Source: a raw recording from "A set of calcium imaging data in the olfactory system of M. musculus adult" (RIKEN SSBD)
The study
The authors use two-photon GCaMP imaging in living adult mice to record olfactory sensory neurons (OSNs), their axon terminals in bulb glomeruli, and mitral/tufted cells, comparing activity during nasal airflow and during odors.

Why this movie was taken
It is one trial of a series on mechanosensory (airflow) responses, not chosen for its content. It shows OSN cell bodies in the olfactory epithelium; GCaMP (variant not recorded) brightens when calcium rises. Artificial sniffing, about one cycle per 0.6 s (inferred), is followed probably by an unnamed odor; site and odor are inferred from a folder name. Stimulus times were not recorded; odor onset near 49 s is inferred from other trials and unconfirmed here. Both panels show the same 509 x 24 µm strip, 0.66 µm per pixel. Top: fluorescence, gray, lightly smoothed. Bottom: dF/F against the 42-47 s mean, blurred 3 µm: black no change, red +18%, yellow +48%, white +90% or more, blue -15%, cyan -30%. 282 frames, 0.106 s apart, each the mean of 3 scans, cover 30.0-59.8 s of a 60 s recording. There is no motion or bleaching correction, and airflow may move the tissue.

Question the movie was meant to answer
Does calcium in OSN cell bodies change during artificial sniffing or the probable odor period, and if so when and in which cells?

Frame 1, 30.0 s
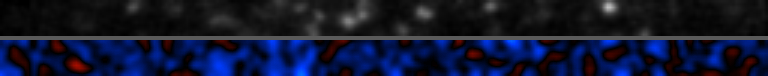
The cell bodies here belong to olfactory sensory neurons, bipolar cells that send a dendrite with odor-sensing cilia into the nasal mucus and an axon to a bulb glomerulus. In OSNs generally, a bound odorant receptor acts through Golf and adenylyl cyclase III to raise cAMP, opening CNG channels; calcium entry and the calcium-activated chloride current depolarise the cell, and spiking brings more calcium into the soma, where GCaMP reports it. Other work shows that some OSNs also respond to airflow pressure, apparently through the same cAMP pathway. The trial asks whether rhythmic artificial sniffing alone, or a probable later odor, drives these somata, and whether each recruits all cells or only some.

At 30.0 s no cell stands out as strongly active. A few somata are bright among many dim neighbours, but brightness alone could reflect more GCaMP, higher resting calcium or better focus. Most of the strip sits modestly below its own 42-47 s level, with small weak patches above it that are probably mostly noise. Because that reference probably falls within sniffing, the deficit could mean calcium rises later, but a slow tissue shift or drift in focus would look similar. One frame cannot separate these, nor show whether sniffing has begun.

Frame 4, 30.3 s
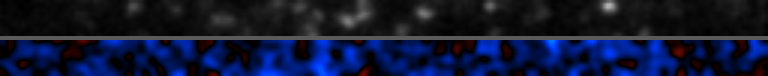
The sensory neurons show no detectable calcium response over these 0.3 s. The same few somata stay bright, with no lasting rise in any of them and no obvious sideways displacement. The weak patches above reference appear in different places from one frame to the next, without staying on a cell body. GCaMP signals generally take a few tenths of a second or more to decay, and somatic calcium in OSNs often clears more slowly still, so a real transient should have persisted in the same cell. This supports the earlier reading of those patches as mostly noise.

The modest deficit relative to 42-47 s persists across most of the strip, so it is a sustained offset, not a single-frame fluctuation. Its cause, lower calcium now or a slow focus change, remains open. The interval spans only about half of one inferred sniff cycle, too little to test for a sniff-locked rhythm.

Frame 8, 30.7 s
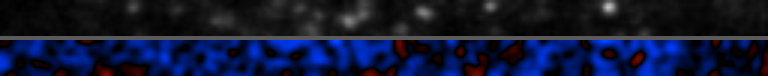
The sensory neurons again show no calcium response that outlasts the flicker. The bright somata hold steady, and a weak above-reference patch among dim cells at 30.6 s is gone 0.1 s later, faster than somatic calcium and GCaMP would normally decay. Such patches are probably photon noise, which produces large fractional swings where baseline fluorescence is low.

The record now covers slightly more than one inferred sniff cycle. Averaged over the whole strip, fluorescence does swing, but only by about 2%: from roughly 3% below the 42–47 s level at 30.1 s to 5% below at 30.5 s and back at 30.6 s. One swing cannot show a sniff-locked rhythm, and it is too small for a large, synchronous calcium pulse in these somata. It does not rule out airflow sensitivity: slow calcium clearance could merge small sniff-by-sniff inputs into a steady elevation, and responses in a few cells could be hidden in the noise. The modest deficit relative to 42–47 s persists, its cause still unresolved.

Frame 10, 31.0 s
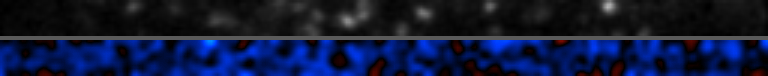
The sensory neurons remain without a detectable calcium response. The brightest soma averages about 8-10% below its 42-47 s level at both 30.7 and 31.0 s, with only a small excess at its margin at 30.7 s, and the same cells stay bright throughout. A margin that brightens while the cell body does not is noise or slight tissue movement, and is not evidence of firing.

About one and a half inferred sniff cycles have now passed. The strip average crests at 30.1 and 30.6 s and dips at 30.5 and 31.0 s, a ripple of about 1% either way that is too faint to see in any single cell. Its spacing is near the 0.6 s sniff period, so it may already be paced by airflow, but it is far too small for large synchronous calcium pulses in these somata, and movement could make it. The deficit is several times larger than this ripple and persists through it. If it reflects calcium, it is a steady lower level rather than the trough of a sniff-locked oscillation; a slow focus change remains equally possible.

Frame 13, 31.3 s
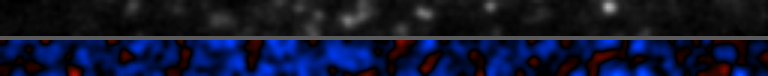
The sensory neurons still show no convincing calcium response in single cells, and the bright somata hold their level and position. One small spot beside a dim soma, between the two bright cells nearest the far end of the strip, deserves watching. It sits weakly above reference at 31.1 s, is strongest at 31.2 s at about +10%, and has almost gone by 31.3 s. Staying in place for about 0.2 s is longer than most of the flicker, but the spot is off-centre on the cell and no matching brightening is clear in the fluorescence. Chance noise on a low baseline remains the likelier explanation; a repeat at the same place would favour a real transient.

The deficit looks slightly more broken up by 31.3 s because the strip average has risen by about 1.5 points since 31.0 s. That is the third small crest in a row, after 30.1 and 30.6 s, at roughly the inferred sniff period. The epithelium therefore probably already feels rhythmic airflow. A ripple of under 1% either way could come from tissue moving slightly with each sniff, or from a very small calcium change; it maps onto no particular soma.

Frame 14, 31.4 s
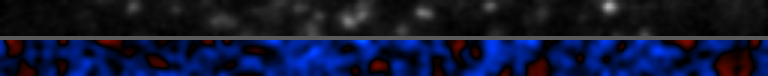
The sensory neurons still give no convincing calcium response, and the bright somata keep their position and approximate brightness. Weak above-reference signal at the margin of the brightest soma at 31.3 s has dropped to or below reference by 31.4 s, faster than somatic calcium and GCaMP would normally clear, so noise or slight movement is the better explanation.

Near the dim soma flagged earlier, a weak patch is again above reference, but it lies toward the edge of the strip and no matching soma brightens. This is not a clean enough repeat to count as a transient. Another patch, close to the far end, persists and enlarges between these two frames, but it covers dim tissue where small fluctuations give large fractional changes. It needs to last longer before it suggests a cell responding.

The small shared crest at 31.3 s has slipped back by about half a point, as the earlier ones did, and most of the strip remains modestly below its 42-47 s level. The neurons have not built up calcium over these first two sniff-length cycles.

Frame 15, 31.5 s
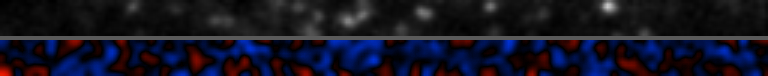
The sensory neurons may be showing a small shared rise, but no individual soma clearly responds. Within 0.1 s the strip goes from mostly below its 42-47 s level to a mixture of weak positive and negative patches, from one end to the other. These patches do not follow cell outlines, and the bright somata stay nearly unchanged, with at most a very slight displacement.

A weak airflow-driven calcium increase shared by many cells could produce this, but GCaMP and calcium entering the soma usually build up more slowly. A small tissue or focus movement, or a fluctuation in overall signal, is at least as likely. Real calcium should outlast the next few frames; a shift recurring about every 0.6 s could be airflow-driven movement or calcium.

The patch near the far end has broken up, so it was probably noise. The new, stronger spot at the opposite end lies in a dim corner without a visible soma and is equally weak evidence.

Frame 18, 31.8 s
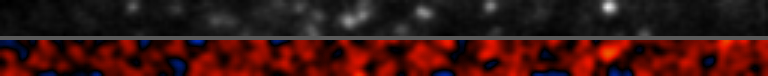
The sensory neurons now sit in a real shared fluorescence rise, not flicker. Over about 0.3 s the strip climbs from about 4% below its 42-47 s level to 7% above it, each frame building on the last. This extends the hint at 31.5 s, outlasts the earlier noise and is several times larger than the faint sniff-length ripple before it. The climb is slow enough to be GCaMP following calcium, perhaps as airflow drives many neurons through the cAMP pathway.

The rise, however, is unselective. The brightest soma and its bright neighbour each gain about 25 points, most other somata 9 to 20, and dim tissue between them rises as well. Unresolved, out-of-focus neurons could add signal there, but nearly every bright cell scaling up together is what the epithelium moving into better focus would also produce, and an odor-like choice of particular cells is absent.

The brightest soma's increase is centred toward one side of the cell by 31.8 s. That favours slight displacement, possibly added to a calcium rise. A fall back within a few tenths of a second would suggest movement; slow decay would favour calcium.

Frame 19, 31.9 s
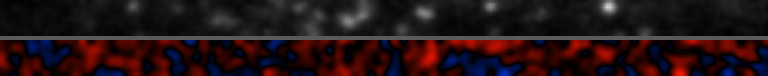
The sensory neurons lose much of their shared fluorescence rise within about 0.1 s. The strip falls from about 7% above its 42-47 s level to about 2% above, with roughly three quarters of it still weakly raised, and the brightest soma drops from clearly raised to only slightly raised. OSN somata generally pump out and buffer calcium over longer times, and GCaMP unbinding adds delay, so so fast a fall is hard to explain by calcium alone. That the climb at 31.8 s was driven by calcium through the cAMP pathway is therefore less likely.

The brightest soma's remaining excess lies toward one edge, with a faint deficit on the opposite edge, as a slight displacement would produce. Epithelial movement or a brief focus change, perhaps from airflow, is now the better explanation. A small residual calcium rise remains possible because the strip has not fully returned to its earlier deficit. One rise and fall does not establish a sniff-locked rhythm.

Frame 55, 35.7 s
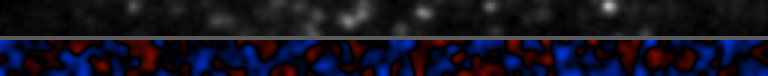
The sensory neurons lose their shared rise by about 32.0 s and show no clear response afterwards. From its peak at 31.8 s the strip drops below its 42-47 s level within 0.2-0.3 s, dips briefly, rebounds and settles about 0.5-1% below it through 35.7 s. Somatic calcium reported by GCaMP should not fall that fast and then rebound, so movement or a focus shift of the epithelium is the better reading.

The early deficit of about 4% has mostly closed, and it closed as a step during this event rather than by slow drift. In repeat trials of the same cells a similar step comes about a second later or not at all, so it is not tied to a fixed point in the sniffing schedule; a jump of the tissue would explain it, though slightly higher resting calcium is not excluded.

A sniff-paced rhythm is present but tiny. Strip fluorescence rises and falls by about 1% every 0.6 s. Such a faint ripple can be tissue moved by airflow as easily as calcium. No single soma stands out from it, and weak excess among the dim cells is no stronger than in tissue without a visible soma.

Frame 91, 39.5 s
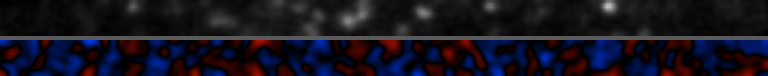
The sensory neurons show no calcium response in individual cells over these 3.8 s. The bright somata keep their positions and approximate brightness, and patches in the strip rearrange without staying on a cell body, as expected of noise on dim tissue. The brightest soma is weakly below reference at 36.4 and 37.6 s, but both dips fall in troughs of the shared sniff-length ripple and last only a few tenths of a second, so they need no fall in calcium.

Nothing like the shared rise at 31.8 s recurs. The ripple continues, with the strip cresting about every 0.6 s and varying by about 1% either way. It does not grow from cycle to cycle. Slow-clearing somatic calcium added by each sniff should build up, so its absence argues against marked accumulation here. A steady, already elevated level would stay hidden, because the reference itself probably falls within sniffing.

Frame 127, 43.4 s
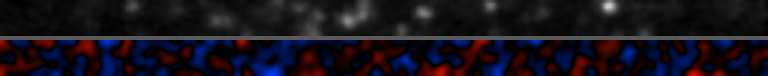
The sensory neurons show no convincing calcium response over these 3.9 s. The strip is slightly above its 42-47 s level at 40.2 and 40.8 s and slightly below it at 40.0 and 40.6 s: these are successive crests and troughs of the faint 0.6 s ripple, at most about 2% either way, and not a slow swing.

One soma, between the clustered pair and the two bright cells nearest the far end, rises to about +11% at 40.2 s but is back at reference 0.1 s later. It then wavers between about -8 and +7%, again brightest at 41.6 s. A calcium transient would outlast one frame; a cell carried slightly through focus by each sniff would waver like this. The brightest soma dips weakly at 40.8 s and recovers by 41.5 s, which is equally brief.

From 42 s the frames fall inside the reference window, so their average closeness to zero is built in and cannot show that the neurons are at rest; only changes within the window are informative.

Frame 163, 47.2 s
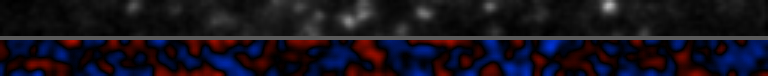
The sensory neurons show no lasting calcium response over these 3.8 s: the bright somata keep their positions and approximate brightness, while weak patches rearrange without staying on a cell. What does recur is a faint ripple at the 0.6 s sniff period, nearly 1% either way across the strip and about 2-3% in the brightest soma, its bright neighbour and the soma between them and the clustered pair. The clustered pair runs in the opposite phase, and the whole tissue shifts sideways by only about 0.02-0.03 µm with the same timing. Airflow should not raise calcium in one soma exactly when it lowers it in another, so the ripple is probably mostly tissue moving with each sniff, although a small calcium part cannot be excluded.

Dim tissue toward the far end is about 1% above reference at 44.0-44.6 s and about 1% below at 47.2 s, no more than this ripple, and no distinct soma follows it.

Nearly all these frames lie inside the reference window, so a steady sniff-driven calcium level would be hidden. They do show a fairly stable baseline before the inferred odor near 49 s: a convincing odor response should stay on a soma and exceed this flicker, roughly 20% in dim tissue.

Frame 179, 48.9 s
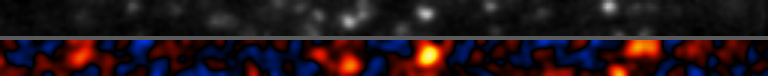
A subset of sensory neurons now shows the first convincing calcium response. The soma between the clustered pair and the two bright cells nearest the far end starts rising between 48.3 and 48.6 s and reaches roughly +75% by 48.9 s, visibly brightening in raw fluorescence. One soma of the clustered pair follows more weakly, as do dim spots near the brightest soma and toward the opposite end, probably faint neurons with low resting GCaMP signal.

The brightest soma and its bright neighbour stay near reference, so focus or movement cannot easily explain this. Selectivity fits odor: each OSN typically expresses one receptor type, so only cells with matching receptors would open CNG channels and fire. The onset slightly precedes the inferred 49 s, which is only approximate; a change in airflow remains possible. The build-up over at least 0.3 s fits calcium accumulating in the soma, and it has not visibly peaked.

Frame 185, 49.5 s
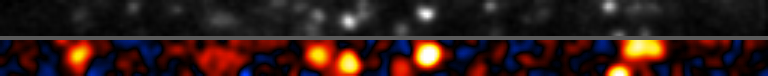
The responding sensory neurons keep accumulating calcium, and the response stays confined to a subset of cells. The strongest soma passes +90% by about 49.2 s and now rivals or exceeds the formerly brightest soma in raw fluorescence; beyond that the dF/F scale saturates, so a peak could be missed. The responding soma in the cluster climbs from about +20% to +60%, a dimmer cell beside it and one near the opposite end reach roughly +45-50%, and the faint cells near the formerly brightest soma rise further. A dim cell beside the strongest soma joins from about 49.3 s and reaches roughly +20%.

The formerly brightest soma and its bright neighbour still stay near reference, which argues against shared movement or focus. The cluster soma pauses near +45% from 49.1 to 49.3 s before climbing again, which would fit odor arriving sniff by sniff, though airflow movement at the same period could also shape it. Overall calcium entry outpaces clearance, probably during odor-driven CNG-channel opening and spiking. Different sizes could reflect receptor affinity, but GCaMP level and focus also matter. A broad, dim soma between the opposite-end responder and the cluster is weakly raised (about 15-20%), near noise level; persistence would suggest late recruitment.

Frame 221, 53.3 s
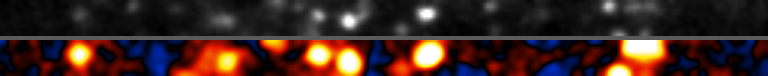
The sensory neurons move from rising calcium to their peak, still in a subset of cells. The responding cluster soma reaches the +90% display limit by about 50.1 s and its dimmer neighbour by 50.8 s. The opposite-end responder climbs to roughly +85-90%, and the strongest soma and the faint cells near the far end stay at the limit. The broad, dim soma does persist: its brighter side reaches about +60-70% by 51.4 s while the other side stays near +30%, so it may be two overlapping neurons. A cell at the strip's edge joins from about 49.8 s and reaches +35-40%, and a weaker spot at the other edge, beside the broad soma, reaches about +25%.

Raw fluorescence, which is not limited in most of these cells, shows them cresting near 52 s, about 3.5 s after the first onset. By 53.3 s the dimmer cluster cell has lost almost a fifth of its rise, whereas the strongest and the broad soma hold. Calcium entry therefore roughly balances clearance in some cells and already falls short of it in others, probably with odor still present. Later, weaker recruitment could reflect lower receptor affinity or slow odor build-up in mucus, though low GCaMP would also delay detection. The dim cell beside the strongest soma fades from about +34% to +22%, more than its noise, which suggests early adaptation. The formerly brightest soma remains near reference, again arguing for selectivity.

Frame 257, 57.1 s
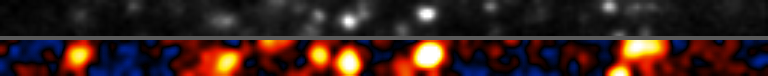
The responding sensory neurons stay active as the same subset, but most now lose calcium slowly and at different rates. The dimmer cluster cell slips from close to the +90% limit at 53.3 s to roughly +60-65% by 56.5-57.1 s, and the opposite-end responder falls from near the limit to about the same level. In raw fluorescence the dimmer cluster cell keeps about half of its peak rise, the opposite-end and faint far-end cells about two thirds, and the main cluster soma over 80%. The strongest soma barely declines, and the brighter side of the broad, dim soma holds near +65-75%.

The formerly brightest soma stays near reference, which argues against general bleaching or focus loss. Gradual, unequal decline probably reflects adaptation: in OSNs generally, calcium-calmodulin desensitises CNG channels (PMC12549891), and adenylyl cyclase and phosphodiesterase are regulated as well (PMC7198493). Falling odor concentration, affecting weakly driven cells first, could look similar. Nothing here shows a sharp odor offset.

The edge cell dips at 54.6 s and partly recovers; being cut by the strip border, it is sensitive to small movements. The dim cell beside the strongest soma stays weakly raised near +20%, so its earlier fading was not a full return to rest.

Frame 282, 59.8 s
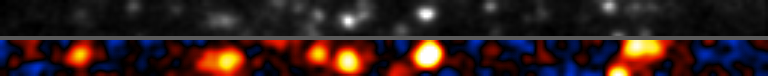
The responding sensory neurons keep losing calcium slowly and unequally, but none of the clear responders returns to rest before the movie ends. The opposite-end responder and the dimmer cluster cell slip from about +60% to +40%, and the edge cell fades, unevenly, toward +20%. The main cluster soma falls to about +75-80% and the faint far-end cells drop below the +90% limit, to roughly +60-80%; in raw fluorescence these far-end cells have lost about half of their peak rise. The strongest soma stays saturated, and the brighter side of the broad, dim soma holds near +60-65%. Fluctuations in dim tissue remain noise-sized.

The broad soma's persistence argues against falling odor alone, which might be expected to release such a modest responder early. Cell-specific adaptation is probable, though differing receptor affinities could also explain it. The formerly brightest soma stays near reference, again against general bleaching.

Overall, a subset of OSNs gives a sustained response from about 48.5 s, fitting odor. Before it, no soma responds convincingly. The shared rise near 31.8 s falls too fast for calcium alone, and the faint 0.6 s ripple is probably mostly tissue movement, so weak or steady airflow responses are not shown but cannot be excluded.

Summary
Olfactory sensory neurons detect odorants on mucus-bathed cilia. In OSNs generally, receptor-driven cAMP opens CNG channels, and depolarisation and spiking raise somatic calcium, which GCaMP reports. Other work shows that some odorant receptors also sense mechanical stimuli through the same Golf and adenylyl cyclase III pathway (PMC7198493).

From 30 to about 48.3 s no individual soma responds convincingly. Strip fluorescence does carry a faint ripple, about 1% either way every 0.6 s, from the start. Some cells brighten while others dim, and the tissue shifts by about 0.02-0.03 µm in step, so it is probably mostly airflow moving the epithelium. A larger shared rise builds from 31.5 to 31.8 s and is gone by about 32.0 s, too fast for somatic calcium alone.

Between 48.3 and 48.6 s one soma begins a strong rise, reaching about +75% at 48.9 s and over +90% by 49.2 s. A cluster soma, its dimmer neighbour, a cell near the opposite end and faint cells near the brightest resting soma follow by about 48.9 s; a broad, dim soma, a dim cell beside the strongest and an edge cell become clear by about 49.8 s. Most crest near 52 s and then decline at different rates, while the strongest barely falls. Odor-driven calcium entry with unequal adaptation probably explains this.

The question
For the probable odor period the answer is clear: calcium rises from about 48.5 s in roughly ten to twelve somata or spots, and most stay raised to the end. The 48.9 and 59.8 s frames show this against the 35.7 s patchwork. The brightest resting soma and its bright neighbour stay near reference, so shared movement or focus cannot easily explain it. In three other trials of the same field the same cells respond in nearly the same order, the strongest always crossing its noise near 48.5 s. The odor as cause remains inferred from timing and selectivity.

For artificial sniffing the answer is partial. There is a rhythm at the sniff period, with the same timing in all four trials, but it looks mostly mechanical and no soma shows a convincing calcium response before 48.3 s. The rise near 31.8 s shifts to about 32.6 s in one other trial and is missing in two, so it is not tied to the sniffing schedule. A reference within sniffing hides any steady elevation, so weak or tonic airflow responses remain possible.

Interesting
1. Recruitment is staggered. The strongest soma reaches half of its rise at about 49.2 s, most others at 49.4-49.9 s, and the brighter side of the broad soma only at about 50.6 s. The late rise of the broad soma repeats in all four trials and, being measured against each cell's own maximum, is not just late detection of a dim cell. Lower receptor affinity or slower odor access could delay it. The lag is fairly certain, the cause is not. Test with a concentration series and a measured odor time course.

2. Decline differs between cells. In raw fluorescence the dimmer cluster cell keeps only about 30% of its peak rise by 59.8 s, and the opposite-end and faint far-end cells about half, while the broad soma's brighter side keeps about 90% and the strongest falls little, although its centre is saturated. This ranking repeats in the other trials, so drift is an unlikely cause. It suggests cell-specific adaptation, such as calcium-calmodulin desensitisation of CNG channels (PMC12549891), with moderate confidence; differing affinity under falling odor is the alternative. Test with longer pulses, a measured odor time course and blocked calmodulin desensitisation.

3. The brightest resting soma never responds convincingly, in this trial or the others, while faint cells beside it exceed +90%. Its brightness could mean high GCaMP expression, raised resting calcium or poor health, besides an unmatched receptor. The non-response is fairly certain, its meaning a guess. Test with an odor panel, forskolin and ratiometric calcium imaging.

